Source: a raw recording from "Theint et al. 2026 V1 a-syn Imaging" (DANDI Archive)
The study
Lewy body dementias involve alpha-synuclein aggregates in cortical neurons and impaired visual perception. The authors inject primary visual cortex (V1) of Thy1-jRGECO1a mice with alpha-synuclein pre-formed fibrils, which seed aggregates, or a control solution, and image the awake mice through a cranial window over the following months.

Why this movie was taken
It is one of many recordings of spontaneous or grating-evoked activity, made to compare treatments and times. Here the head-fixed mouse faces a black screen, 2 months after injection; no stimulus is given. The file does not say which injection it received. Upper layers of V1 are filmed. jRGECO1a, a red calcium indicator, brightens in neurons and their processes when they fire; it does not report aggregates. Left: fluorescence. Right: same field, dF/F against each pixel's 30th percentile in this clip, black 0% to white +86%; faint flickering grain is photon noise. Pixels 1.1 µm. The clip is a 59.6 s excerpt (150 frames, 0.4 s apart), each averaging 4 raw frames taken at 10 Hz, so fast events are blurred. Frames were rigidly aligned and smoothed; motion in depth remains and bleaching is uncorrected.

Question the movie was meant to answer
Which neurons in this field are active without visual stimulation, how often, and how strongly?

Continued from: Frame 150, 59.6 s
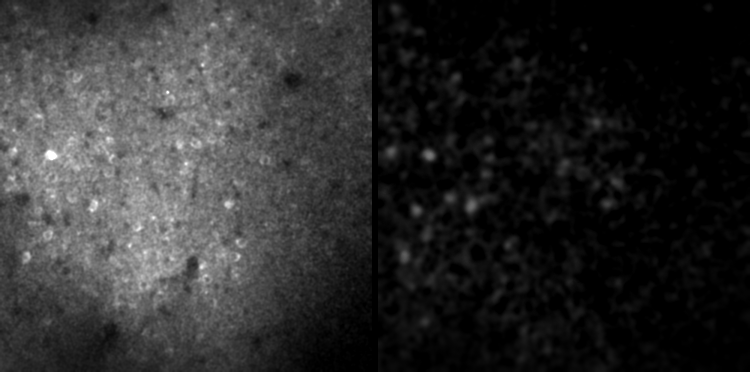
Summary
Layer 2/3 of V1 here is probably a network of excitatory neurons held sparse by inhibition. Spike bursts let in calcium, jRGECO1a brightens, and the signal halves in about 0.1-0.4 s in visual cortex [PMC6181368; PMC4846379]. In this clip a typical event keeps about 40% of its height one frame (0.4 s) later. Without visual stimulation, recurrent, thalamic and arousal-related input probably drives the firing.

Most activity came as brief turns by different neurons. The main exception was a long-active neuron: moderately raised at 2.8-3.6 s, bursting at 11.2 and 12.8 s, sustained from 14.0 to 18.0 s, then firing again around 22, 25.2, 31.2-32.4, 33.2-34.0, 43.6, 52.4, 54.4-55.2, 56.0 and 58.0-59.2 s. Between these it fell silent for seconds, as at 26.4-30.8, 34.8-38.8 and 46.0-48.8 s. A partner near the field edge joined some episodes but not others.

Broad rises in somata and neuropil occurred around 16.0, 31.6, 39.6, 42.4, 51.2, 54.0, 56.0 and 58.4-59.2 s and often collapsed within a frame or two. Ring-shaped somata lost clearly more contrast than the added haze explains only around 14.4-16.4 s, so movement blurred that episode. In the later rises the rings persisted, and a real, shared but brief increase in activity is the likelier explanation.

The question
The movie answers this partly. The long-active neuron is the clearest responder: about thirteen episodes above +40% in one minute, several at the top of the +86% scale (15.2, 25.2, 54.8, 56.0, 58.8 s), so their true peaks are unknown. Second is a soma beside the upper vessel, with about eight episodes above +40%, five near or at the top of the scale (33.6, 43.2, 49.2, 52.4 and 54.4 s). Its immediate neighbour, closer to the vessel, fired separately at 39.6, 56.0 and about 58 s. The partner was strong at 2.4-3.2 and 14.8-16.8 s and moderate at 33.6, 39.6 and 56.0-56.4 s; a soma just below it was active at similar times, so their signals mix. Many others fired once or twice, some strongly, including five together at 51.2 s.

The scale ceiling, small residual movement and 0.4 s averaging prevent an exact count and hide single spikes. The unknown injection and single recording allow no conclusion about alpha-synuclein.

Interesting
1. The long-active neuron alternates between runs of bursts and silences lasting several seconds. Slow changes in its excitability or in its input could do this. Its repeated activity is nearly certain; the cause is not. Its constant brightness in the fluorescence view is no clue, because it saturates that display. Targeted patch recording, repeated sessions and later staining for cell type and phosphorylated alpha-synuclein could separate the causes.

2. The long-active neuron and its partner overlap at 2.4-3.6, 14.0-16.8, 33.6 and 56.0-56.4 s and are quiet together at 46.0-48.8 s, but separate at 11.2, 25.2, 52.4 and 54.8 s. They may share some input without being tightly coupled. Confidence is low with so few events. Longer recordings, correlations against time-shuffled data and paired patching would test this.

3. Neuropil rises across the field with scattered somata, then drops in under a second. In other V1 recordings neuropil fluctuations are coherent over at least 200 µm, more so than cell firing [PMC5519560], which suggests shared input. Arousal or body movement may supply it, and the one clear blur near 16 s hints that movement can coincide. That the later rises are not mainly movement is moderately certain; their source is open. Pupil and running measurements and a calcium-insensitive marker would distinguish these.

